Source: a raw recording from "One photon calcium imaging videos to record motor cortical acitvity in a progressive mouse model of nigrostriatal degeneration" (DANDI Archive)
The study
The authors image primary motor cortex (M1) repeatedly in freely moving mice doing a reach-to-grasp task, comparing controls with MitoPark mice, a model of progressive parkinsonism that gradually loses nigrostriatal dopamine neurons.

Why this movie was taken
It is one of many sessions, from several mice and ages, and was not chosen for its content. This is control mouse ncb1898 at the 16-week age point. Excitatory neurons, listed as layer 5 intratelencephalic (IT), express viral CaMKII-GCaMP6f (brighter when calcium rises as a neuron fires). They are seen from the side through an implanted prism lens with a head-mounted one-photon microscope at 20 Hz. Left: fluorescence with out-of-focus glow; any blood vessels look dark. Right: same field, local dF/F minus its 25 px blur, which removes field-wide changes, zeroed at each pixel's 25th percentile, from -0.2% (black) to +3.0% (white); active neurons flash as bright spots, but vessel edges can show with motion or width changes. The clip is a 59.45 s excerpt, 171 frames, each averaging 7 raw frames (0.35 s), so faster events are blurred. No motion or bleaching correction was applied here. Reach times and spatial scale are not given; the view may be rotated or mirrored.

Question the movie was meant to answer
Which M1 neurons are active during a task session in a control mouse, where and when, as a comparison for MitoPark mice?

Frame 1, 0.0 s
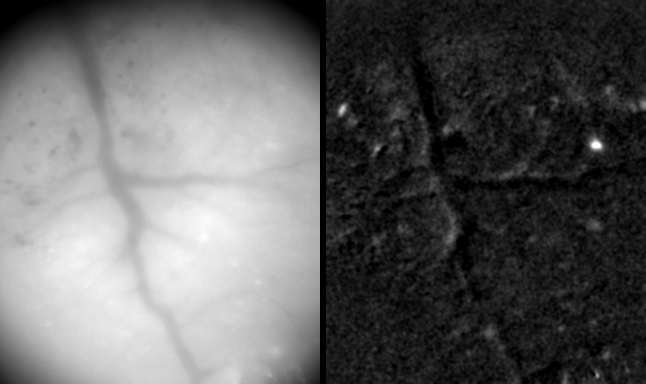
Excitatory neurons of mouse M1, listed as layer 5 IT cells, fill this tissue beside the prism face. From other work, IT neurons link the cortical areas of both hemispheres and project to striatum on both sides; they combine sensory, premotor and thalamic input and help shape reaching. When one fires, calcium enters through voltage-gated channels and binds GCaMP6f, which brightens within about a tenth of a second and fades over several tenths or longer, so a flash reports recent spiking, probably a burst. Dopamine from the midbrain tunes this circuit through striatum and direct cortical fibres; MitoPark mice gradually lose the nigrostriatal part, and this control gives the intact pattern for comparison.

At this moment firing is sparse. One neuron above the large vessel's long side branch is strongly active, a compact soma well above its baseline, and a weaker one lies across the trunk near the field's edge. Most other cells are near their own low level, though weak or out-of-focus activity would be missed. The haemoglobin-filled trunk and branches absorb light; their paired bright and dark edges suggest that tissue has shifted slightly or vessels have changed width, not neuronal firing. Whether the mouse is reaching is unknown.

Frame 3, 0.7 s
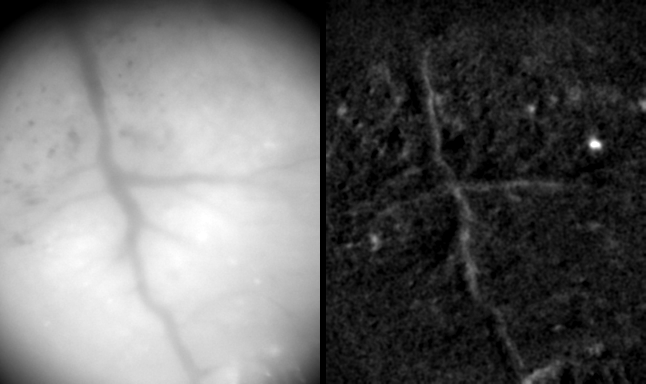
The strongly active neuron above the side branch keeps a high calcium level throughout. Its soma stays at or near the top of the display range, so a modest fall could be hidden. GCaMP6f usually fades within several tenths of a second, so the cell is probably still spiking or clearing calcium from a large burst.

Around it, activity shifts between cells rather than rising together. The weaker neuron across the trunk fades, while another on that side, lower down, brightens by 0.3 s and remains visible, though less compact, at 0.7 s. Two small cells above the side branch stand out at 0.3 s, but only one clearly persists. This suggests sparse, staggered firing, though no link to a reach can be made.

The trunk and branches change from paired edges to pale lines together within 0.7 s. Tissue movement or a focus shift explains this better than dilation, which usually develops over a second or more; it is not neuronal firing.

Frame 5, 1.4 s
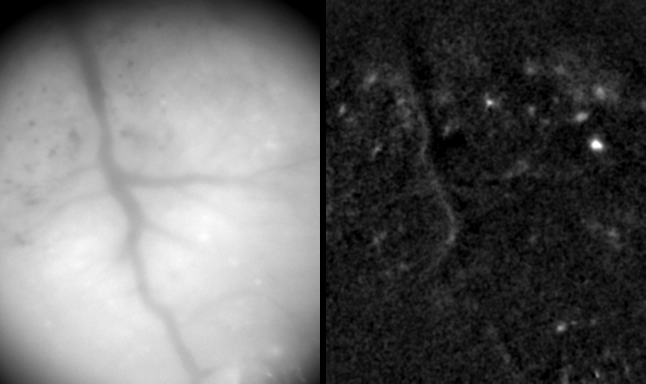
More neurons join in, mainly on the strongly active cell's side of the trunk, above the side branch, while that cell keeps its high calcium level. One neuron nearer the trunk is barely above baseline at 1.0 s and clearly bright by 1.4 s. Another, close to the persistently active cell, appears only at 1.4 s, and the small cell that persisted earlier fades as they rise. Far below the side branch, a separate soma lights up by 1.0 s and stays on. The lower cell across the trunk dims.

These staggered onsets suggest that different inputs, or different thresholds, drive individual cells, rather than one shared burst; a common movement-related drive could still recruit them in sequence. The hazier glow near the upper cluster could be deeper somata or neuropil.

The pale vessel lines largely vanish within 0.35 s, leaving a faint edge along the trunk. Such rapid reversal strengthens the case for tissue movement over dilation.

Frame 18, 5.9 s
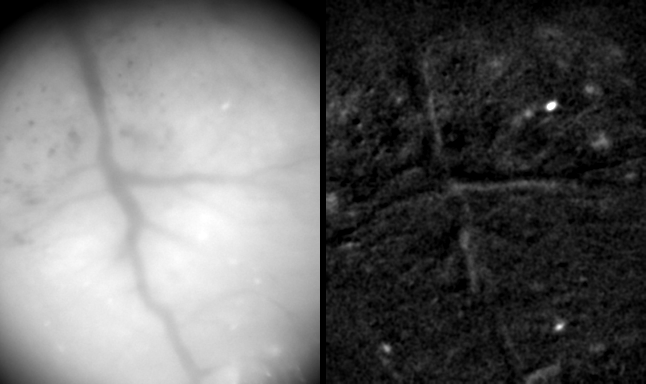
The active set of neurons turns over. By 2.1 s, two neighbours of the persistently active cell join it at high calcium, and another neuron brightens below the side branch near the field's edge. One neighbour was a hazy spot at 1.4 s, so at least part of that glow came from a soma. The three cells then fade over 2 to 3 s, slower than GCaMP6f decay alone, so firing probably tapered rather than stopped abruptly.

Other cells follow: by 4.5 s, one across the upper trunk and one far below on that side. By 5.2 s, a previously quiet neuron between the fading trio and the trunk fires strongly and stays bright, while the low soma below the side branch recovers after dimming. This suggests that changing inputs recruit small, partly overlapping groups; whether this tracks a movement is unknown.

From 5.2 s, paired edges along the side branch and embossed tissue indicate a shift, which could alter weak signals but hardly explains the compact new flash.

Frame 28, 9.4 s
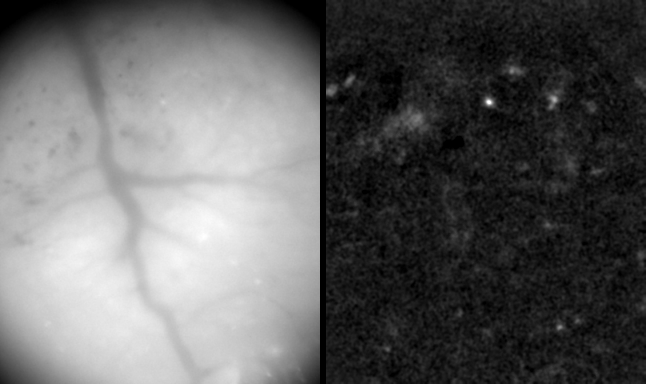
Activity passes to a new set of neurons. The cell recruited around 5.2 s stays near the top of the display range through 6.6 s, then fades as a close neighbour rises. They form a joined pair at 7.0 s and separate spots by 7.7 s, with the first cell still in place, so a second cell or process fits better than tissue drift. Both remain active at a lower level, the neighbour flaring again near 9 s.

Nearer the trunk, the soma that first lit up at 1.4 s is faint at 8.4 s, bright by 8.7 s and still bright at 9.4 s, so the same neuron bursts again about 7 s later. The low soma below the side branch climbs to a peak near 6.5 s and then declines over seconds, probably as firing tapers, whereas the one far below across the trunk flares afresh at 6.3 and 7.7 s before fading, which fits repeated bursts. Across the upper trunk, a cell near the field's edge is bright by 7.7 s and later dims.

A broad glow beside the trunk strengthens by 9.4 s; it may be deeper somata or neuropil. Vessel edges, renewed around 7.7 s, have almost vanished, so the tissue has probably returned near its usual position. The compact soma near the trunk outlasts that shift, supporting real firing.

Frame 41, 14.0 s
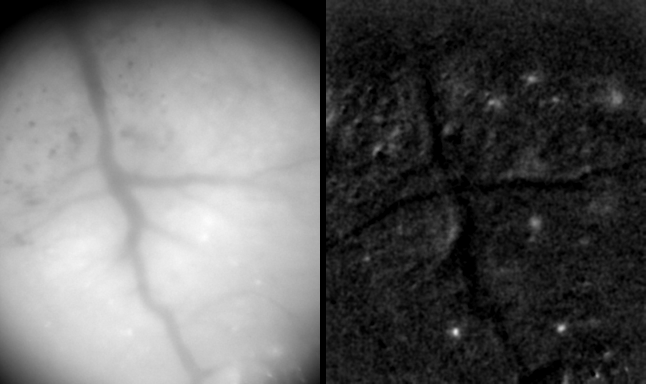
Firing passes through several more small sets of neurons, now reaching further below the side branch. The near-trunk soma declines steadily from 9.4 s, falling below half its peak by 10.8 s and lingering dimly for another second or so. Across the upper trunk, the cell that fired near 4 s flares again at 10.1 s, peaks by 10.5 s and stays weakly visible to 12.6 s. The low soma below the side branch climbs again by 10.8 s, dips at 13.3 s and recovers by 14.0 s, so it probably receives repeated drive; the streak beside it could be a dendrite or neighbouring cells.

Just below the side branch, one cell bursts at 11.9 s and again at 12.9 s, while another climbs slowly to about 13.6 s. High above the branch a further neuron is bright from 12.2 to 13.6 s. Across the trunk, one neuron is bright only from 12.9 to 13.6 s, fitting a brief burst, and another rises strongly by 14.0 s, visible in raw fluorescence too. The hazy glow there shifts along the trunk, suggesting that different out-of-focus sources contribute.

The vessels reverse from pale to dark within 0.7 s as tissue becomes embossed, again favouring movement or refocus over dilation; weak spots there are unreliable.

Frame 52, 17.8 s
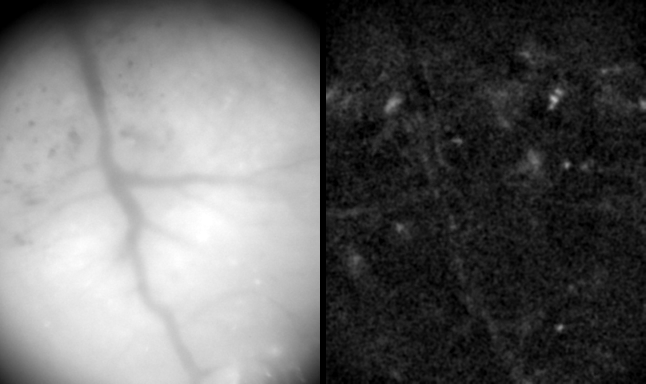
Strong firing shifts back above the side branch, in a neuron used before. The cell that dominated around 5.9 s, faint at 14.0 s, is back at the top of the display range by 15.0 s, showing in raw fluorescence too, and weakens by 17.8 s. An adjoining spot stays at its baseline until 15.7 s, then peaks at 16.4 s as the first cell declines; such separate timing fits a neighbouring soma recruited in turn better than one soma and its dendrite. Farther out, a chain of spots lights up in order, the outermost at 14.7 s and the last at 15.4 s, and is mostly dim by 16.8 s, so these are brief, staggered bursts.

Across the upper trunk, diffuse glow at 16.1 s sharpens into a bright soma-like spot by 17.1 s, then dims; its tail may be a dendrite. Just above the side branch, a small cell peaks near 17.1 s beside a lasting diffuse glow. Meanwhile the lower cell across the trunk fades within about 1 s of 14.0 s, and the soma below the side branch fades too.

A small dark mark beside the trunk brightens on one flank in a single slow step, complete by about 17 s. It then holds its level, which fits a shifting speck or other structural change better than spiking.

Vessels turn from dark to faintly pale by 15.4 s, again favouring movement, but the strongest cells outlast this change.

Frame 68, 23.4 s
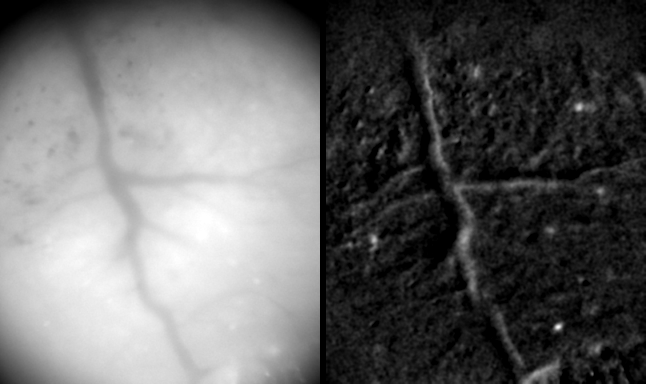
Firing thins out above the side branch, then resumes in different cells, while one neuron far below keeps going. The low soma below the side branch turns on at about 18.2 s and is still bright at 23.4 s, with a partial fall at 19.6 s and a fresh rise at 20.3 s; that far outlasts one GCaMP6f decay, so it probably fires repeated bursts. The beaded row fades by 19.6 s as a neighbour nearer the trunk flares briefly. By 20.6 s most upper cells are near baseline, so the low soma is driven at least partly independently.

Just above the side branch, one cell peaks at 18.5 s, nearly disappears, and is bright again at 21.7 s, suggesting two separate bursts. High beside the trunk, one neuron also peaks near 22 s; two smaller spots beneath it brighten together with a tissue shift, so they are doubtful. By 22.4 s, a compact neuron near the former row fires strongly and another lights up just below the side branch; both remain at 23.4 s.

Strong paired vessel edges at 23.4 s indicate sudden tissue displacement, perhaps from mouse movement, making new faint spots unreliable.

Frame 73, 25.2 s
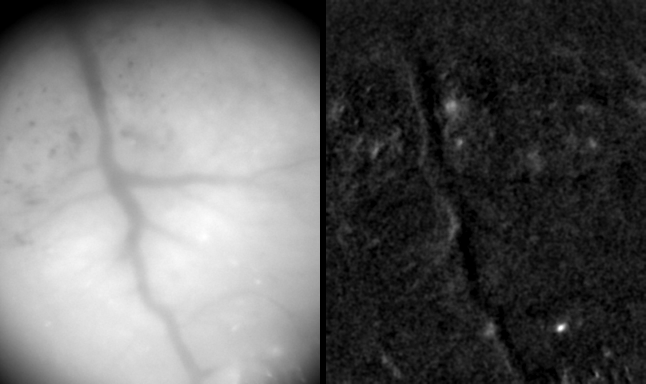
The low soma below the side branch keeps its calcium high while the others hand over again. Its run began at about 18.2 s; it sags at 23.8 s, recovers by 24.1 s and then holds near the top of the display range, so its drive is renewed as well as sustained. The compact neuron near the former row fades between 23.8 and 24.8 s, as do two cells below the side branch and one across the trunk. These declines fit calcium clearance once firing slows.

Replacing them, the soma above the side branch that dominated the opening second lights up weakly by 24.5 s and dims by 25.2 s, probably a short burst long after its first. A broad glow beside the upper trunk grows from 24.5 s and is strong by 24.8 s; its soft outline suggests an out-of-focus soma or several cells. The small pale spot below it is visible throughout, but it has kept one level since about 17 s, so it is probably not firing in bursts.

The trunk's paired edges swap sides between 23.4 and 25.2 s, which fits tissue shifting back and across rather than dilation, so new faint spots along it remain doubtful.

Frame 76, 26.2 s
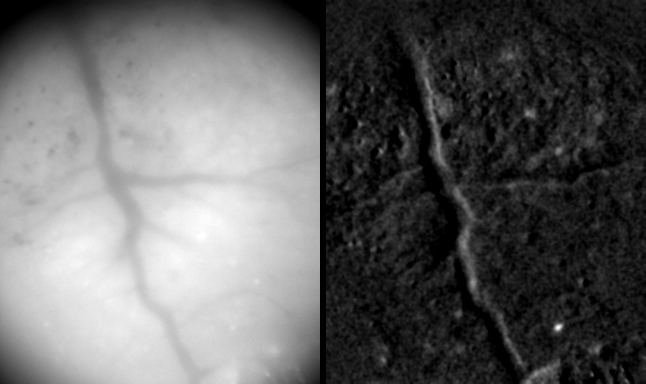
The low soma below the side branch holds its calcium near the top of the display range, so its sustained or repeated drive, visible since about 18.2 s, continues. The other active neurons keep changing over. Beside the upper trunk, the broad glow weakens by 25.9 s, fitting clearance as firing slows, while the pale spot below it keeps its level once movement is allowed for. At that moment three modest spots appear farther from the trunk: the middle one is still compact at 26.2 s, the uppermost is hazier and the outer one has mostly faded. These are probably small, brief bursts.

The 25.9 s rises are credible because vessel edges have almost vanished, meaning the tissue is near its usual position. Several streaks across the trunk weaken at the same time, so they probably owed much to displacement. By 26.2 s the tissue has swung the opposite way: the trunk's paired edges are reversed and the low soma has shifted slightly with it. Dilation would not carry a distant soma along, so movement is the better explanation, and the new faint spot just above the side branch is doubtful.

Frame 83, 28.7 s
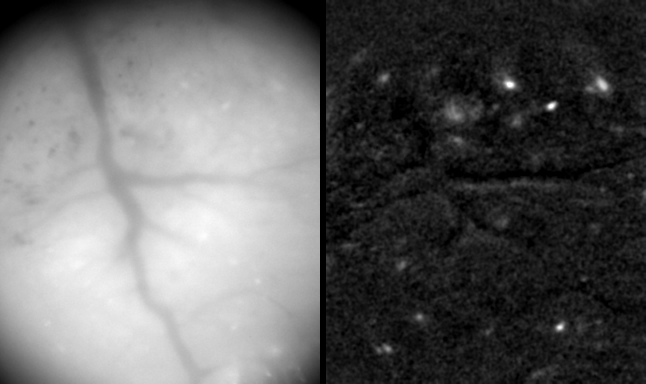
Firing picks up again above the side branch, with cells recruited in steps rather than together. The spot just above that branch, which I called doubtful, now looks like a real cell: it brightens to 27.3 s while the vessel edges weaken, then fades by 28.3 s. A neuron far out begins hazily at 26.9 s and stays bright from 27.3 s, while two cells below the branch are clear only around 27.3 s, fitting short bursts. One upper soma then rises abruptly at 28.3 s, and a second climbs from 28.0 s; both are strong at 28.7 s. Neither is new: the first flared briefly near 19 s, and the second is the neuron that dominated around 6 and 15 s, so the same cells are being recruited again. The broad glow by the upper trunk returns with them, so these sources may share some drive.

Across the trunk, several weaker cells are also active by 28.7 s. The low soma stays active throughout, now for more than 10 s. It dips at 26.9 s and rebounds by 27.3 s, so its drive comes at least partly in renewed bursts that outlast these handovers.

The trunk's edges vanish as the side branch's sharpen, suggesting that tissue now shifts mainly along the trunk.

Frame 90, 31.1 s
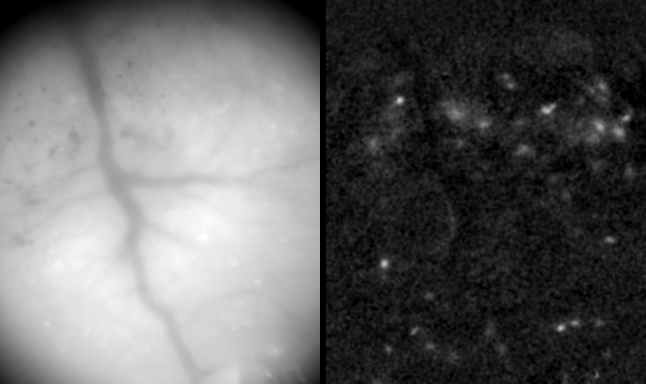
Firing passes from the two strongest upper neurons to a looser, more widespread set. Both keep high calcium to 29.4 s, then decline over about 1 s, slowly enough to suggest that firing tapers. The fall is credible because vessel edges have nearly vanished by 30.1 s. One then partly brightens again as a two-lobed shape at 30.8 s, perhaps with a neighbour or dendrite joining in.

As they fade, a neuron across the upper trunk rises from 30.1 s and stays bright. Far out above the side branch, several somata and surrounding haze strengthen together at 30.8 to 31.1 s, suggesting partly shared drive. The lower cell across the trunk becomes compact and bright by 31.1 s.

The broad glow by the upper trunk dips at 30.1 s, then regrows while the two upper somata stay weak, which weakens my earlier idea of shared drive. The low soma dims clearly by 30.4 s, then partly recovers beside a row of fainter spots, so its long drive has faltered rather than ended.

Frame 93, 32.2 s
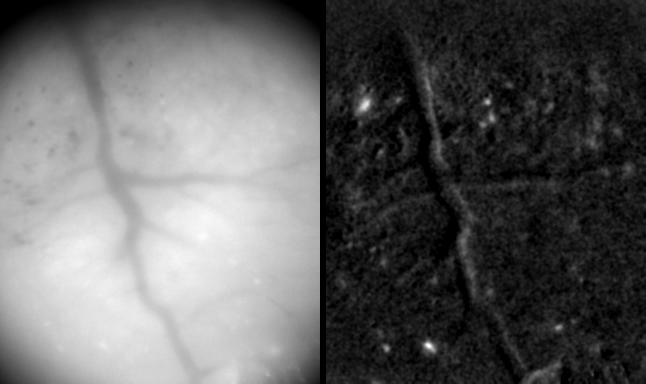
Firing moves from the broad set into two strongly active neurons across the trunk and a tight trio above the side branch. Near the field's edge, haze at 31.5 s becomes a bright, soma-like body by 31.8 s. Far below, another neuron climbs over the same interval and is visible in raw fluorescence too. Both rise before the large tissue shift at 32.2 s, supporting real bursts that may share some drive.

The trio turns on in steps: the spot beside the broad glow brightens first, at 31.5 s, then its upper neighbour peaks at 31.8 s as the first weakens. The spots may be adjoining somata or include a dendrite. Meanwhile the glow, the far-out cluster and the lower cell across the trunk fade by 31.8 s, probably as firing slows and calcium clears. The low soma dims again by 32.2 s, suggesting its long drive is waning, though the abrupt paired trunk edges indicate displacement that could exaggerate this last drop.

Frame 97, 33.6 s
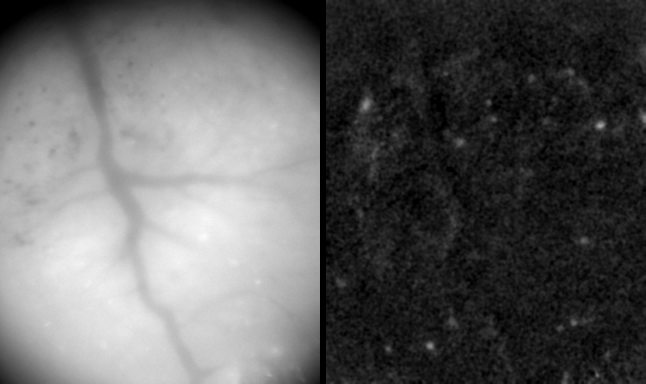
Firing falls away in the previously active set while a few new cells start. Across the trunk, the neuron near the field's edge and the one far below both decline over about 1.5 s from 32.5 s. The far one falls somewhat faster, reaching about half its peak by 33.2 s, a difference that unequal bursts or unequal clearance could produce. In the trio, the lower spot strengthens at 32.5 s as the upper one weakens, suggesting at least partly separate sources; both are faint by 33.2 s.

The vessel edges nearly vanish by 32.9 s, yet the low soma below the side branch stays dim, so its decline was real and its long drive has largely ended. A spot beside it brightens at 33.2 s, probably a neighbour or process.

With tissue steadier, a far-out neuron above the side branch fires abruptly at 33.2 s and another source at the field's edge appears by 33.6 s. The small pale spot near the trunk also stands out, but its level hardly changes, so it is probably not a newly firing cell.

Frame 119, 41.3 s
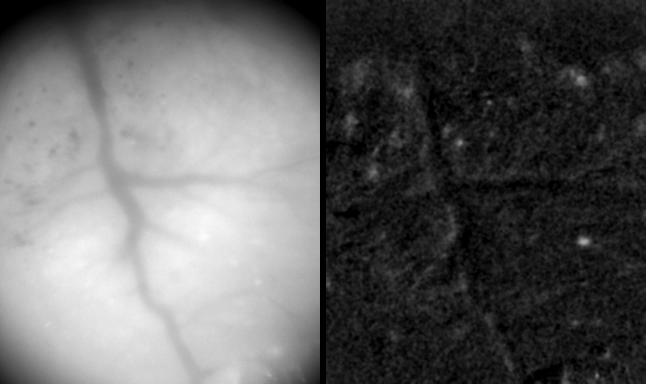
Firing spreads through several small groups of neurons, peaks at about 35 to 37 s, then thins. Across the trunk far below, a cell that fired at 4 to 8 s is strongly active again from 33.9 s and fades slowly after 35.3 s as its neighbour goes quiet; another beside the lower trunk bursts at 33.9 to 34.6 s. At the field's edge across the upper trunk, a source is intense from 35.0 to 36.4 s, and one at the opposite edge below the side branch is active over nearly the same time. Far out above the branch, several compact cells join by 35.3 s. The near-trunk soma seen at 1.4 and 9 s then fires again, rising at 36.4 s, peaking at 37.1 s and declining to 41 s. These slow falls suggest tapering bursts; two cells beside the lower trunk appear only around 37.1 to 37.8 s, so their bursts were shorter.

By 38.5 s few cells stand out, and at 39.9 s, when vessel edges nearly vanish, they are still quiet, so this lull is probably real. A neuron midway below the side branch then fires at 40.2 s and again at 41.3 s, while two-lobed glow far out brightens. The pale spot beside the trunk brightens and dims with tissue shifts, not with bursts of its own.

The trunk turns from pale to paired edges by 38.8 s, indicating tissue displacement and making nearby streaks unreliable.

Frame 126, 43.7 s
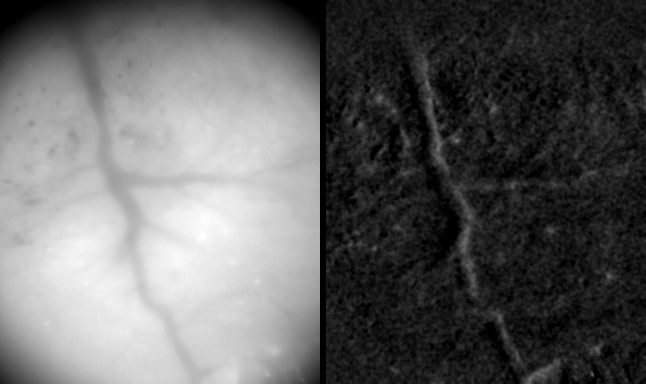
Firing dies down across the field, with only brief new bursts. The strongly active neuron midway below the side branch still has high calcium at 41.6 s, dims by 42.0 s and is no longer distinct by 42.7 s, a fall fast enough to fit GCaMP6f decay after a burst ends. The far-out two-lobed source spreads into a hazier glow, then disappears over the same interval. The dimming at 42.0 s is credible because vessel edges have almost vanished.

Two small spots beside the trunk stay visible to about 43.4 s, but they brighten and dim mainly with tissue shifts and the clearer one has kept a nearly constant level, so they are poor evidence of firing. At 43.0 s, one neuron beside the side branch and another across the upper trunk fire briefly. The first is still visible at 43.4 s after the branch's edges fade, so it is probably a real cell; it lies where a cell flared at 18.5 and 21.7 s.

From 42.7 to 43.7 s the trunk reverses from dark to pale with a dark flank, favouring tissue displacement. This may hide weak cells, but the quiet began before it, so most of the lull is probably real.

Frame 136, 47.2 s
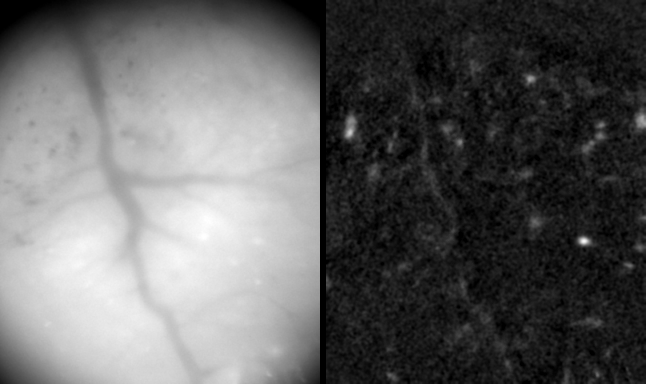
Firing recovers from the lull and recruits neurons on both sides of the trunk in steps. Two compact cells, one above and one below the side branch, flash briefly at 44.1 s. Vessel edges weaken unevenly after this and have nearly vanished by 45.5 s, yet only modest spots stand out, so the quiet was largely real. The small paired spots beside the trunk come and go with these tissue shifts and probably do not mark new firing.

Across the upper trunk near the field's edge, one spot rises by 45.1 s and an adjoining one from 46.2 s. Together they look like a single elongated source that stays strong to 47.2 s, but the delay suggests a neighbouring cell joining in rather than one soma and its dendrite. Below the side branch, the neuron that fired at 41.3 s starts weakly at 46.2 s, is bright by 46.5 s and peaks at 46.9 s, a larger burst than before. Far out above the branch, two cells flare at 45.1 s, a cluster follows at 46.2 s and changes members by 47.2 s, when a source at the field's edge joins. This staggered recruitment suggests a shared increase in drive reaching cells with different inputs or thresholds; a link to movement remains untested.

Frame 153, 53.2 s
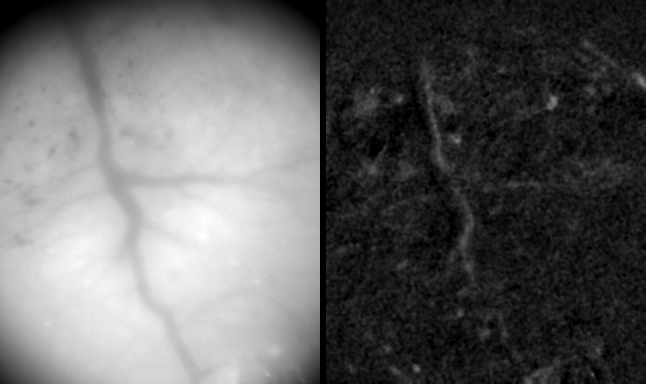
The recruited group falls silent at different rates while a second set of neurons fires and fades. The intense cell below the side branch dims by 48.3 s and is gone by 49.3 s, fitting calcium clearance soon after its burst ends. The far-out cluster fades over a similar time, while the source across the upper trunk stays bright to 49.7 s and weakens by 50.4 s. Any shared drive therefore ended unevenly. As this happens, between 48.3 and 49.3 s, brief bursts appear in scattered cells: high above the side branch, well below it, beside the lower trunk and across it, with a strong source at the field's far edge. Vessel edges are faint at 50.4 s, so the thinning that follows is probably real.

A cell just above the side branch, active in earlier bursts, brightens again at 50.7 s with a weaker one below the branch, and both fade by 52.1 s. Farther above, diffuse glow gives way to a compact soma by 52.1 s, which is quiet by 53.2 s as another neuron above the branch strengthens. The thin line from that neuron toward the trunk could be a dendrite, but the newly pale, dark-flanked trunk suggests displacement and makes such streaks doubtful. The pale spot beside the trunk stays at a nearly steady level, which argues against repeated bursts there.

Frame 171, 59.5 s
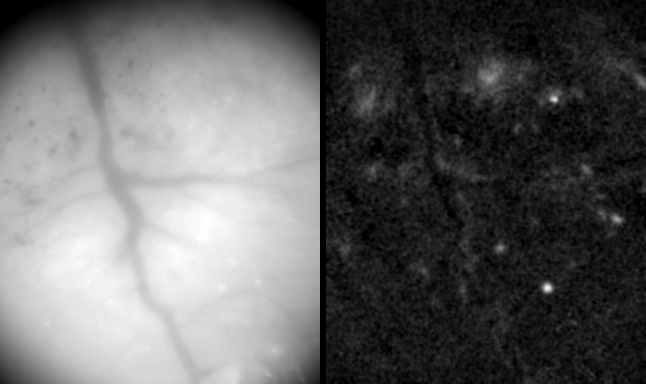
Firing hands over rapidly among small groups while one neuron stays active. Above the side branch, the cell that was strengthening at 53.2 s is bright by 54.2 s with an adjoining spot. That spot soon fades, but the cell stays visible for over 5 s, dipping at 54.9 and 56.3 s and recovering at 55.3 and 57.0 s, so it probably receives repeated drive. Scattered cells on both sides of the trunk are active at 54.2 s, when the trunk's edges have nearly vanished, supporting real bursts. Most fade by 55.3 s as a neuron farther out flares.

By 56.3 s a loose cluster forms around the persistent cell, then thins by 58.4 s, suggesting partly shared drive. Well below the side branch, a soma appears by 58.1 s and climbs until it is intense at 59.5 s. In the last two frames a broad glow swells above the branch, higher and farther from the trunk than the glow of 25 to 31 s, so it is probably a different out-of-focus source. The excerpt thus ends with sparse, staggered turnover continuing; any relation to reaching remains unknown.

